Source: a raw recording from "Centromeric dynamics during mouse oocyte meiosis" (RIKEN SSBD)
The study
The record holds confocal time-lapses on SUMO, PIAS ligases, Sgo2 and PP2A at centromeres, and on centromeric cohesion, in mouse oocytes. Sgo2 (shugoshin 2) is generally known as a protector of centromeric cohesion in meiosis.

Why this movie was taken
It is one of several recordings with the same caption, apparently to follow Sgo2 in living oocytes. One mouse oocyte in meiosis expresses Sgo2-SunTag; no other treatment is stated. Left panel: fluorescence, green Sgo2-SunTag and magenta H2B-mCherry (chromosomes), a maximum projection of 10 planes 2.5 µm apart, so depth is lost and objects at different heights can overlap. Right panel: transmitted light, middle plane only. 0.085 µm per pixel, 30 µm field, so only part of the cell may be in view. 141 frames about 2.1 min apart, 0 to 293.9 min; the stage at the first frame is not recorded. Jumps of the whole field are probably microscope re-centring. Images are smoothed, gamma 0.8, with fixed contrast per channel, so a weak channel can show mostly background; bleaching is uncorrected.
Question the movie was meant to answer (inferred): where is Sgo2-SunTag relative to the chromosomes, and does its signal change over the recording?

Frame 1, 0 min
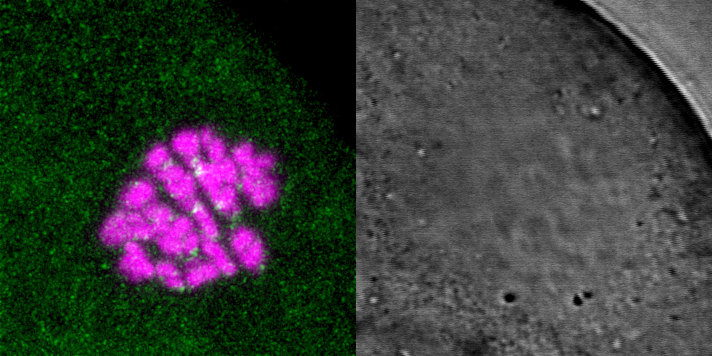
The oocyte is in late prometaphase or metaphase I: its chromosomes are condensed and separately resolved within a rounded disc of about 14 × 17 µm, the outline expected of a metaphase plate seen face-on or obliquely. The stage is my inference. H2B-mCherry marks chunky bodies, probably bivalents, which are homologous pairs held together by crossovers and by cohesin along the arms. Transmitted light shows no nucleus or nucleolus, so the envelope has probably broken down, and the smooth, granule-poor cytoplasm around the chromosomes probably holds the spindle.

In a mouse oocyte, microtubules capture the kinetochores and bi-orient the 20 bivalents over several hours. Separase then cuts arm cohesin at anaphase I, releasing the homologs. From other work, Sgo2 recruits PP2A to centromeres, keeping the cohesin subunit Rec8 dephosphorylated and resistant to separase, so sister chromatids stay joined until meiosis II. The movie asks where Sgo2 sits and whether its level there changes.

At this point Sgo2-SunTag forms a few small foci at the ends and edges of chromosomes and in the gaps between them, as expected for mouse centromeres, which lie near chromosome ends. No kinetochore marker confirms this, and the projection may overlay separate objects. The brightest foci stand well above the diffuse cytoplasmic signal, but that signal fills the cell, so much of the reporter is probably unbound, perhaps including free SunTag-binding antibody.

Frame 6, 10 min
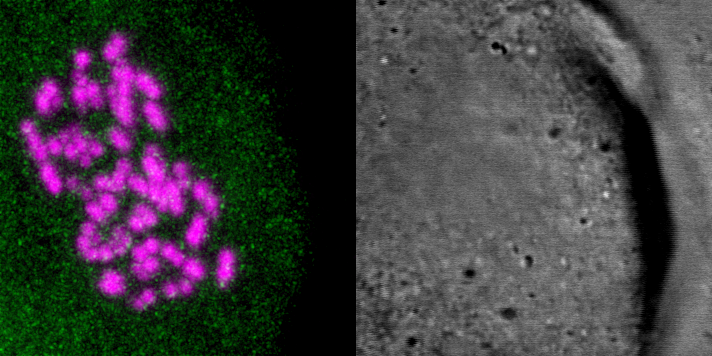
The oocyte has probably entered anaphase I: the bivalents hold together until about 4 min, by 6 min the chunky H2B-mCherry bodies resolve into more numerous, slimmer ones, and by 10 min these spread over about 23 µm as two loosely joined groups. Homologs are probably being pulled apart after separase cut arm cohesin. The prompt, synchronous split supports the earlier bodies having been bivalents aligned on a tilted plate. Nothing here shows cohesin or spindle, and a tilted axis would hide much of the separation.

Sgo2-SunTag foci stand out between and at the ends of the bivalents at 2 min, are already dimmer at 4 to 6 min as the homologs part, and by 8 to 10 min the signal concentrated in foci is about a tenth of its level at 2 min. Cytoplasmic signal persists unchanged, so bleaching alone is unlikely; Sgo2 is probably released or degraded at centromeres. The same loss is reported in fixed mouse spermatocytes by the end of telophase I (PMC2652116), whereas fixed mouse oocytes keep endogenous Sgo2 beside kinetochores into telophase I (PMC8629431). A low residual pool, enough to protect Rec8, could therefore be missed here.

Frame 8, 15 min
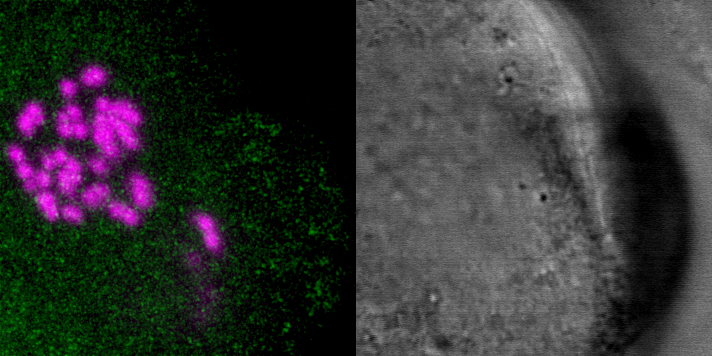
The oocyte continues anaphase I and is probably starting to extrude its first polar body. By 13 min a gap is opening between the two chromosome groups, while the cytoplasm beside the outer group bulges outward; by 15 min the bulge is larger. In mouse oocytes, chromosomes near the cortex organise the actin that drives such protrusion, and anaphase spindle elongation pushes one set into it. No constriction is visible yet.

The retained group now stands alone as roughly 20 short bodies, consistent with one set of homologs whose sister chromatids are still paired. The other group has almost vanished within 2 min, leaving one sharp body and a faint blur. Chromatin cannot disappear that fast, so that set has probably left the imaged depth, by moving along a tilted axis, through refocusing, or both. The sharp body need not be a lagging chromosome.

Sgo2-SunTag forms no convincing centromeric foci on the retained chromosomes, while diffuse signal fills the cytoplasm and bulge, supporting loss from centromeres.

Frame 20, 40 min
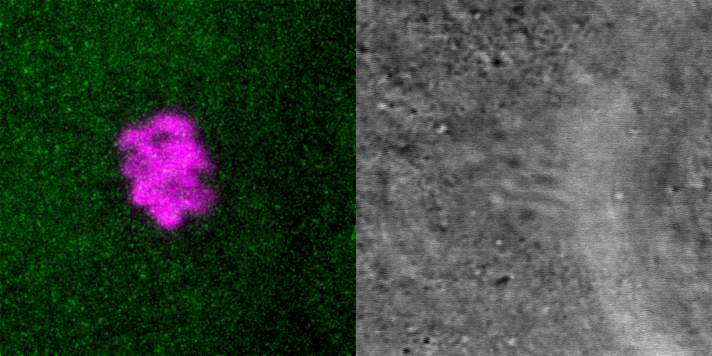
The oocyte is probably in telophase I, gathering its retained chromosomes into one compact mass. The separate bodies spread over about 12 × 14 µm at 15 min draw in to roughly 8 × 11 µm by 27 min, then change little in size while their outlines merge. Shortening kinetochore fibres and chromosome clustering probably drive this; rotation of the set toward edge-on could account for part of it. Mouse oocytes normally enter meiosis II without rebuilding a nucleus, and the lumpy chromatin here shows no sign of one.

The departing set appears only as a faint H2B-mCherry blur, which moves from about 14 to 19 µm away between 19 and 23 min, then leaves the field. Fine striations and a smooth zone on that side of the mass are probably spindle fibres and midzone, though completed cytokinesis is not shown.

Sgo2-SunTag still makes no convincing foci; occasional specks over the chromosomes are no stronger than cytoplasmic noise. The diffuse signal persists and looks slightly brighter, so centromeric reloading has not visibly begun.

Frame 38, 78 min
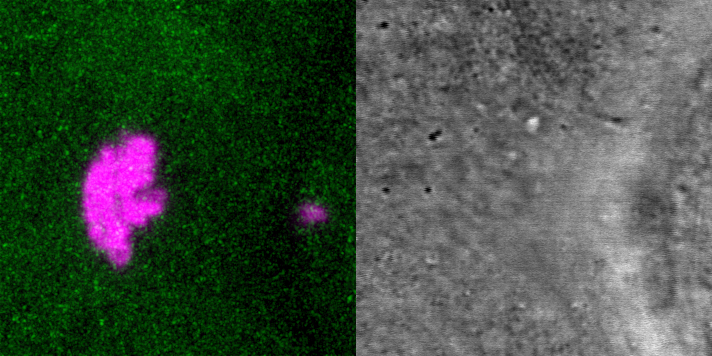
The oocyte is probably finishing telophase I and moving toward meiosis II without rebuilding a nucleus. Between 40 and 52 min the retained chromosomes pack more tightly: the gaps between them close and H2B-mCherry brightens across the mass. From about 61 min the mass slowly lengthens again, and by 71 to 78 min it forms a crescent of about 7 × 12 µm, with one lobe toward the departed set. Early meiosis II spindle fibres reshaping the set could produce this, as could rotation toward edge-on. There is no distinct metaphase plate yet.

A small H2B-mCherry body comes into view at 63 to 69 min and again from 74 min, always about 16 µm from the mass, so re-centring rather than movement accounts for its coming and going. It may be a part of the departed set that lies within the imaged depth, or a lone chromosome left near the division plane. The constant spacing suggests spindle elongation has ended; cytokinesis remains unproven.

Sgo2-SunTag specks over the chromosomes still do not exceed noise, so centromeric reloading is not evident.

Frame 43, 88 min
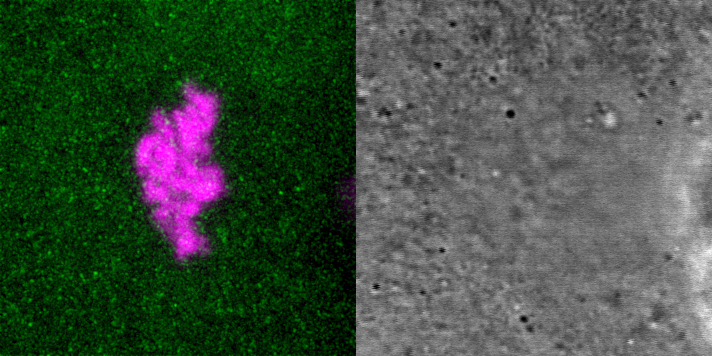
The oocyte is probably entering prometaphase II, with its retained chromosomes starting to loosen from the telophase cluster. Between 78 and 88 min the H2B-mCherry mass lengthens gradually from about 12 to 15 µm while staying roughly 7 to 8 µm wide. From 84 min its outline becomes ragged, with gaps inside and short ends projecting. Fibres of an assembling meiosis II spindle probably pull on individual chromosomes. Rotation could lengthen the projected mass, but is less likely to account for the loosening as well. There is still no orderly plate, and the spindle itself is unlabelled.

The mass lengthens across the axis toward the polar-body side. The chromatin there stays about 15 to 16 µm away until the field edge cuts it off, so the two sets shift together through drift or re-centring and anaphase separation has not resumed.

Sgo2-SunTag specks are easier to see over the loosened chromosomes but no brighter than those in the cytoplasm, so centromeric reloading remains unproven.

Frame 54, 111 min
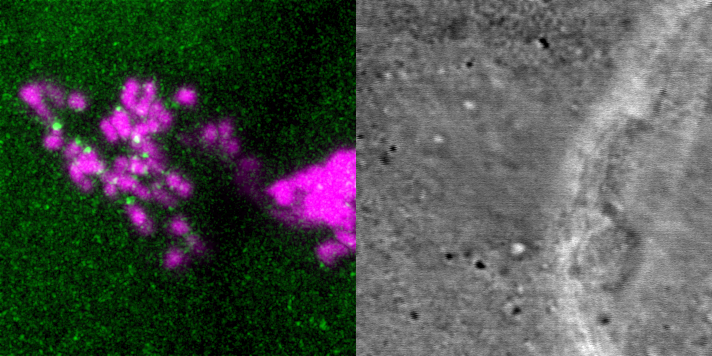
The oocyte is probably in prometaphase II, and Sgo2 is reloading onto its chromosomes. One or two Sgo2-SunTag foci appear at 92 to 94 min, several clearly exceed the cytoplasmic specks from 97 min, and their number keeps growing to 111 min, where earlier in this movie none rose above noise. The first foci appear while the chromosomes are still massed, so new recruitment fits better than mere uncovering. That is about 90 min after the homologs parted. In mouse spermatocytes, Sgo2 is likewise reloaded between the two divisions (PMC2652116).

Between 97 and 107 min the H2B-mCherry mass breaks into short bodies, which by 111 min scatter over about 20 µm without a plate. Many foci lie between neighbouring lobes, as expected if sister chromatids, having lost arm cohesin at anaphase I, remain joined at their centromeres. Overlap prevents counting pairs, so early separation of some sisters is not excluded. Spindle microtubules probably drive the scattering.

A field shift brings in a large chromatin mass beyond the oocyte's boundary, probably the polar-body set. The small faint body is separate from that mass, lies near the boundary, and closes from about 14 to 10 µm from the centre of the oocyte's set between 94 and 105 min. It may be a lagging chromosome drawn back toward the oocyte, though the spreading of the oocyte's set could account for part of the approach.

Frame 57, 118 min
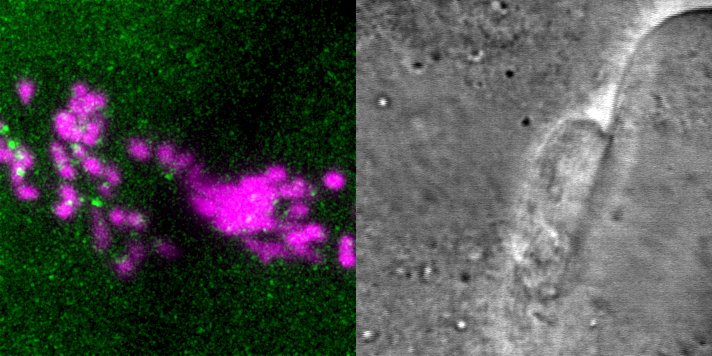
The oocyte remains in prometaphase II, with its chromosomes still spreading rather than gathering on a plate. Between 111 and 118 min gaps widen within the central group, while a second group with bright Sgo2-SunTag foci is drifting out of the field edge. Meiosis II spindle fibres are probably moving chromosomes individually. At 115 min one rod-shaped body has a small focus at one end, as expected for a mouse centromere. Foci persist without clearly brightening further, suggesting that retained Sgo2 outlasts its initial reloading.

The probable polar-body chromosomes are also loosening: by 118 min several bodies project from the far side of their dense mass, with gaps between them. Drift exposes part of this edge, but the gaps widen after it is in view. Weak Sgo2 specks there remain inconclusive.

Several bodies now form a chain between the two sets, so a single lagging chromosome is too simple; depth overlap could join them. Transmitted light shows a sharper membrane boundary, supporting separation of oocyte and polar body, but not proving completed cytokinesis.

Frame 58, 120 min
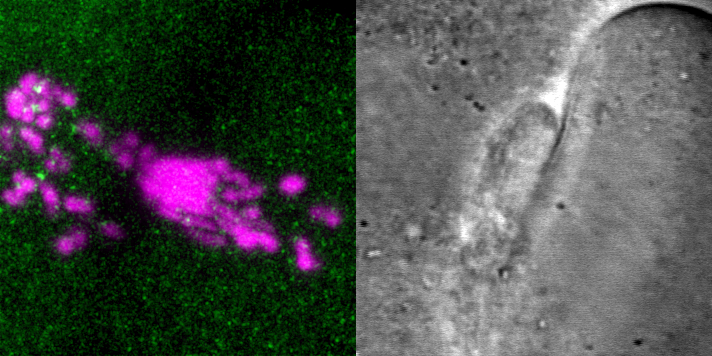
The oocyte remains in prometaphase II, with its chromosomes still scattered and no plate forming. Chromosomes and membrane boundary shift together by about 5 µm, mostly from stage or whole-oocyte movement, and this carries the second group almost entirely out of view. Small rearrangements within the central group, about 1 to 2 µm, fit spindle fibres moving chromosomes individually, though tilting could contribute.

Two Sgo2-SunTag foci stand out more clearly among the lobes of the tightest cluster, consistent with centromeres between neighbouring arms. One frame cannot separate extra recruitment from altered overlap or depth, but Sgo2 clearly remains bound.

The other set continues to disperse: an isolated body moves from about 10 to 12 µm from the centre of its dense mass. The most distant body was probably just beyond the field edge before. In projection the dense mass now straddles the boundary, so its polar-body identity is probable rather than shown.

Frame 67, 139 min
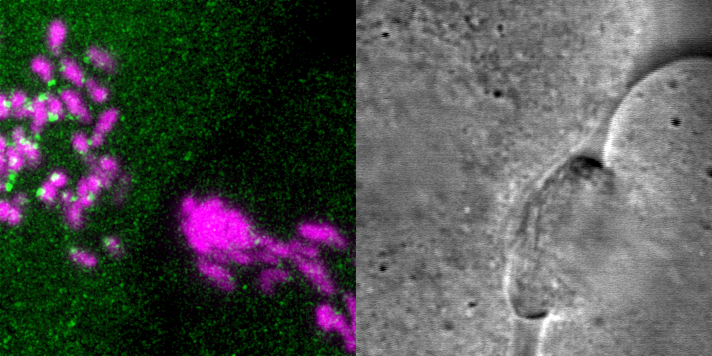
The oocyte remains in prometaphase II, with Sgo2 still accumulating at its centromeres and no plate yet. Sgo2-SunTag foci become larger and brighter from about 124 to 126 min and stay prominent to 139 min; the signal in foci, relative to the chromosome area in view, is nearly twice that at 116 to 122 min. The cytoplasm rises much less, so this suggests a second phase of recruitment. At 132 to 134 min several chromosomes resolve as paired lobes with a focus at or between them, as expected for sister chromatids joined at centromeres, where Sgo2 probably protects the remaining Rec8.

The chain of bodies joins the oocyte's group instead of bridging both sets: it reaches to within about 1 µm of the dense mass at 130 min, then a gap opens to about 5 µm by 139 min. Spindle forces probably draw these chromosomes in, though drift of the polar body could help widen the gap. The sharper membrane now lies between the sets, strengthening the polar-body identification, and chromosomes there continue to string out. Apart from single foci at 126 and 132 min that briefly match the oocyte's, they carry only weak Sgo2 specks.

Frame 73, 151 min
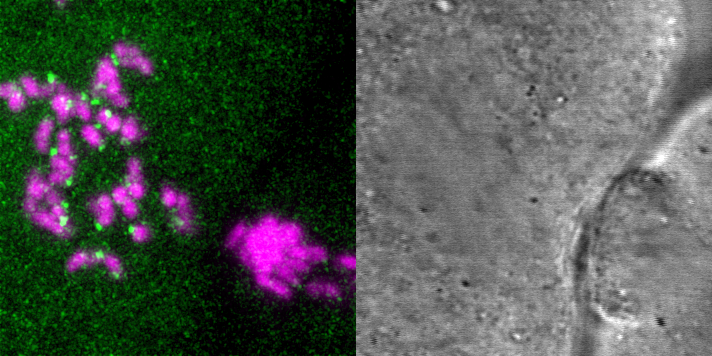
The oocyte is still in prometaphase II, its chromosomes moving individually instead of gathering on a plate. As the field shifts by about 5 µm, more of the set comes into view. By 151 min it spans roughly 16 × 20 µm and surrounds an open centre. Spindle microtubules might hold chromosomes around such a core, and two other oocytes recorded in this series also show chromosomes ringed around an open centre in prometaphase II, but projection could create the ring. The nearest oocyte chromosome is now about 3 µm from the dense mass, down from 5 µm, so the earlier inward movement has not continued.

Sgo2-SunTag stays high without a clear further rise. At 151 min one body shows two splayed lobes with foci between them, fitting sister chromatids with separated arms still joined at protected centromeres.

Beyond the boundary, the strand trailing from the dense mass breaks into separate bodies by 147 min, with no comparable Sgo2 foci. The mass lies inside a rounded profile, only partly in view, that abuts the oocyte, further supporting its polar-body identity. Different Sgo2 retention or loading there is possible, but dense chromatin and depth could hide foci.

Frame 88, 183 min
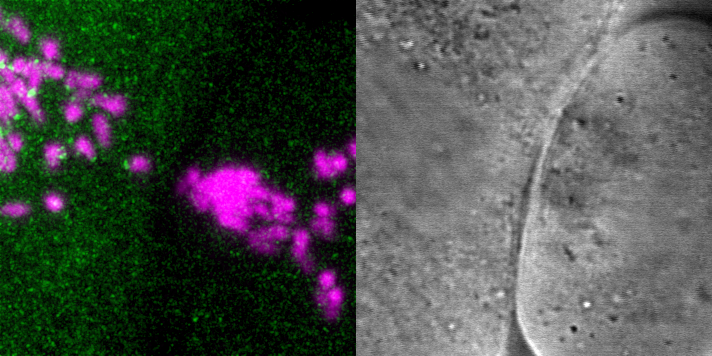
The oocyte remains in prometaphase II, still without a lasting plate. Its chromosomal ring is gone by 155 min, so I would read it as a passing arrangement or projection instead of a stable array. The bodies draw into a tighter elongated group at 168 to 172 min, then lie more separately by 183 min, though the field cuts off part of the set. Spindle fibres probably keep repositioning them without stable alignment.

From 168 min a lone body stays on the oocyte side, about 2 to 3 µm from the dense mass. It may be a sister pair seen end-on or a separated chromatid.

Sgo2-SunTag at the foci declines gradually: relative to the chromosome area in view, the signal slips from about 158 min and is roughly half its 151 min level by 176 to 183 min. H2B-mCherry on the same chromosomes and Sgo2 in the surrounding cytoplasm hold steady, so a change of depth or general bleaching is unlikely to explain all of it. Partial release is the simpler reading; no anaphase II separation is visible.

The neighbouring profile now spans about 28 µm, a large polar body, although another oocyte recorded in this series extrudes one at least as big. Its diffuse Sgo2 signal is lower, with the drop following the boundary, supporting a separate compartment where limited reporter could explain the missing foci. Its dispersed chromosomes are partly revealed by the field shift.

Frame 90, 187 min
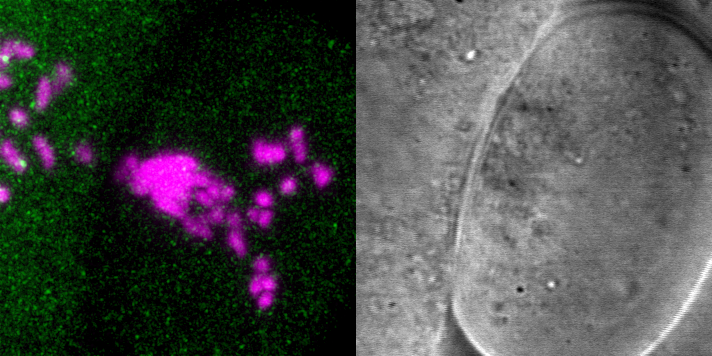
The oocyte remains in prometaphase II, its visible chromosomes still repositioning individually, probably under spindle forces. Several move about 1 to 2 µm relative to one another over 4 min, without a plate or anaphase II separation. The lone body stays about 2 µm from the dense mass but dims, probably because it is leaving the imaged depth.

Sgo2-SunTag foci persist on at least three oocyte chromosomes, one at the end of a rod-shaped body, as expected for a mouse centromere. Most of the set has left view with a field shift of about 5 µm, so further loss cannot be judged.

The probable polar-body chromosomes largely keep their arrangement, fitting weaker spindle activity there, though 4 min is short. The shift reveals more of their enclosing boundary; diffuse Sgo2 inside is faint but exceeds the darkness outside. This compartment therefore probably holds some reporter, yet its chromosomes show no persistent foci, so low supply or poor centromeric binding both remain possible.

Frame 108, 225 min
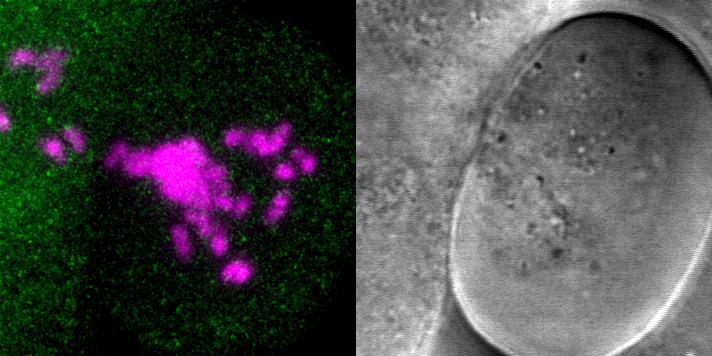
The oocyte appears to remain in prometaphase II, with spindle forces probably still moving its chromosomes. At 206 and 225 min the field covers much the same area beside the polar body as at 187 min, yet fewer oocyte chromosomes lie there. Several have therefore moved out of this area or out of the imaged depth; alignment elsewhere is possible but unseen. Those remaining cluster by 212 min, stretch into a chain by 218 min and lie apart by 225 min.

Sgo2-SunTag foci on these chromosomes are small and weak, while cytoplasmic signal remains strong. Partial release could explain this, but depth, bleaching and the few chromosomes in view leave it open.

The probable polar-body chromosomes largely keep their neighbours over 38 min, supporting slower, weaker forces there. The outermost cluster becomes compact and lies about 10 µm from the dense mass, down from 12 µm; gentle contraction or tilting of the set could explain this. A second rod becomes distinct beside the mass by 218 min, probably by loosening or entering focus. Sgo2 specks there remain inconclusive.

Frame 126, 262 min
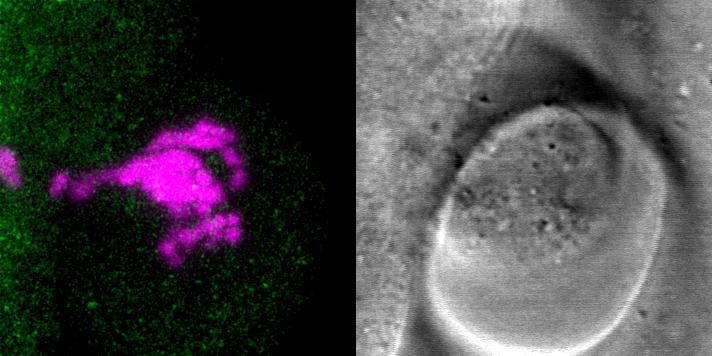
The polar body is changing shape or tilting, and its chromosomes draw together faster than before. The inward drift already under way speeds up from about 231 min: the farthest edge of the outer chromosomes comes in from about 11 to 8 µm from the dense mass's centre, and separate outlines merge. Meanwhile the polar body's midplane outline shortens from about 28 to 21 µm, a gap opens beside it, and granules gather around the chromosomes, leaving a smooth zone. Between 246 and 262 min its diffuse Sgo2 signal also falls by about 40%, while the oocyte's falls less. Actomyosin contraction alone should not dilute the reporter, so tilting or a change of imaged depth probably contributes; leakage during early degeneration is another possibility.

The strand facing the oocyte does the opposite: its tip extends from about 6 to 10 µm from that centre and, in projection, now lies outside the polar body's midplane outline. Near 231 min an oocyte chromosome passes right beside this tip in projection and then moves away, with no visible joining. Some chromosomes may be caught at the junction between the cells, though depth overlap is possible.

Oocyte chromosomes cluster, then leave the field with little movement of the polar-body mass, so spindle forces probably carry them away. With only one body left at the edge, neither alignment nor Sgo2 loss can be judged. Polar-body chromosomes still show no convincing Sgo2 foci.

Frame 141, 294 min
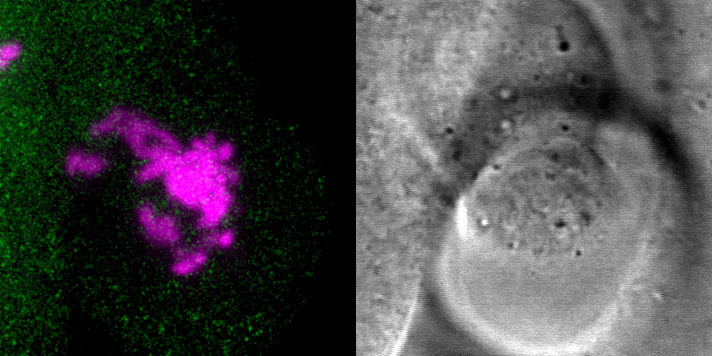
The polar-body chromosomes stop compacting and rearrange, while the oocyte's stage can no longer be judged. The upper arm merges into the dense mass by 269 min, but from 277 to 294 min lower bodies part from it and the strand bends away from its tip. Residual microtubule or cortical forces might do this, as could tilting. The midplane outline also sharpens, blurs and changes size between neighbouring frames, so focus or rotation remains a likely cause of its apparent shrinkage.

The strand's tip stays about 10 µm from the mass, so its extension has stopped. From 283 min it lies near a membrane line where the cells meet, supporting chromosomes at the junction, though projection leaves this uncertain.

Oocyte chromosomes appear only at the field edge, and no anaphase II is visible. Neither set shows convincing Sgo2-SunTag foci, so the movie supports loss at anaphase I and reloading in prometaphase II, but not Sgo2's final state.

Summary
In meiosis I, separase cuts arm cohesin so that homologs part, while, from other work, Sgo2 and PP2A protect centromeric cohesin and keep sister chromatids paired until meiosis II. This oocyte begins with chunky, condensed chromosomes, probably bivalents on a tilted metaphase I plate, carrying small Sgo2-SunTag foci. Anaphase I starts at about 6 min, and the foci fade between 4 and 10 min. A cortical bulge follows at 13 to 15 min, and the departing chromosomes probably enter the polar body.

The retained chromosomes cluster through telophase I without visibly rebuilding a nucleus, then loosen from 84 min. Sgo2 foci return at 92 to 97 min, and the chromosomes then scatter in prometaphase II. The foci strengthen again to about 130 to 139 min and stay high to 151 min, then decline to roughly half by 176 to 183 min. The chromosomes keep rearranging, probably under spindle forces, without a lasting plate in view. Polar-body chromosomes disperse, then partly draw together, slowly at first and faster from about 231 min. After that the oocyte's set is mostly out of view, and anaphase II is never seen.

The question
Partly answered. Sgo2-SunTag lies at chromosome ends and between paired lobes, as expected for mouse centromeres (0, 2 to 4, 120 and 132 to 139 min), but no kinetochore marker confirms this, and the projection can overlay separate objects.

Its level clearly changes: foci disappear by 10 min, stay within noise through about 90 min, then return brighter than before from 92 to 139 min. Persistent cytoplasmic signal argues against bleaching as the cause of the first loss, and the later rise cannot be bleaching. Three other oocytes recorded the same way also lose their foci at anaphase I and regain them about 70 to 100 min later, so the cycle is reproducible. The decline after about 158 min occurs while H2B and cytoplasmic signal hold steady, which favours partial release, but after 187 min too few chromosomes remain in view. Sgo2 is also lost and reloaded between divisions in mouse spermatocytes (PMC2652116), but fixed mouse oocytes retain endogenous Sgo2 beside kinetochores into telophase I (PMC8629431). An undetected residual pool, or a difference between reporter and native protein, therefore limits conclusions about cohesin protection.

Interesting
1. Sgo2 returns to oocyte chromosomes but forms no lasting foci in the polar body, apart from single foci at 126 and 132 min. This is not a rule: in a second oocyte the polar-body chromosomes form clear foci, and in a third only small, weak ones. Limited reporter or weak recruitment could explain the difference; Bub1 and Mps1 kinase activities are needed for Sgo2 localisation in meiosis I (PMC5612927). Confidence is moderate, as dense chromatin may hide foci. Staining endogenous Sgo2, Bub1, Mps1 and a kinetochore marker in both cells would test it.

2. Oocyte chromosomes stay scattered for at least 80 min after reloading, whereas another oocyte in this series forms a compact plate about an hour after its foci return. Slow bi-orientation or a spindle defect is possible; perturbation by the reporter or imaging is less likely to be the whole cause, since that oocyte had both. Confidence is moderate for the scattering and low for the cause. Tubulin imaging over a larger field, with oocytes lacking the reporter, would help.

3. The polar body is large (about 28 µm at 183 min), and some chromosomes lie near its boundary with the oocyte (283 to 294 min). Another oocyte in this series has a polar body at least as big, so size may reflect the culture or imaging rather than this cell. Poor spindle positioning or lagging chromosomes could also contribute. Confidence is moderate for the size and low for the trapping. Three-dimensional membrane, spindle and kinetochore imaging from metaphase I would test it.

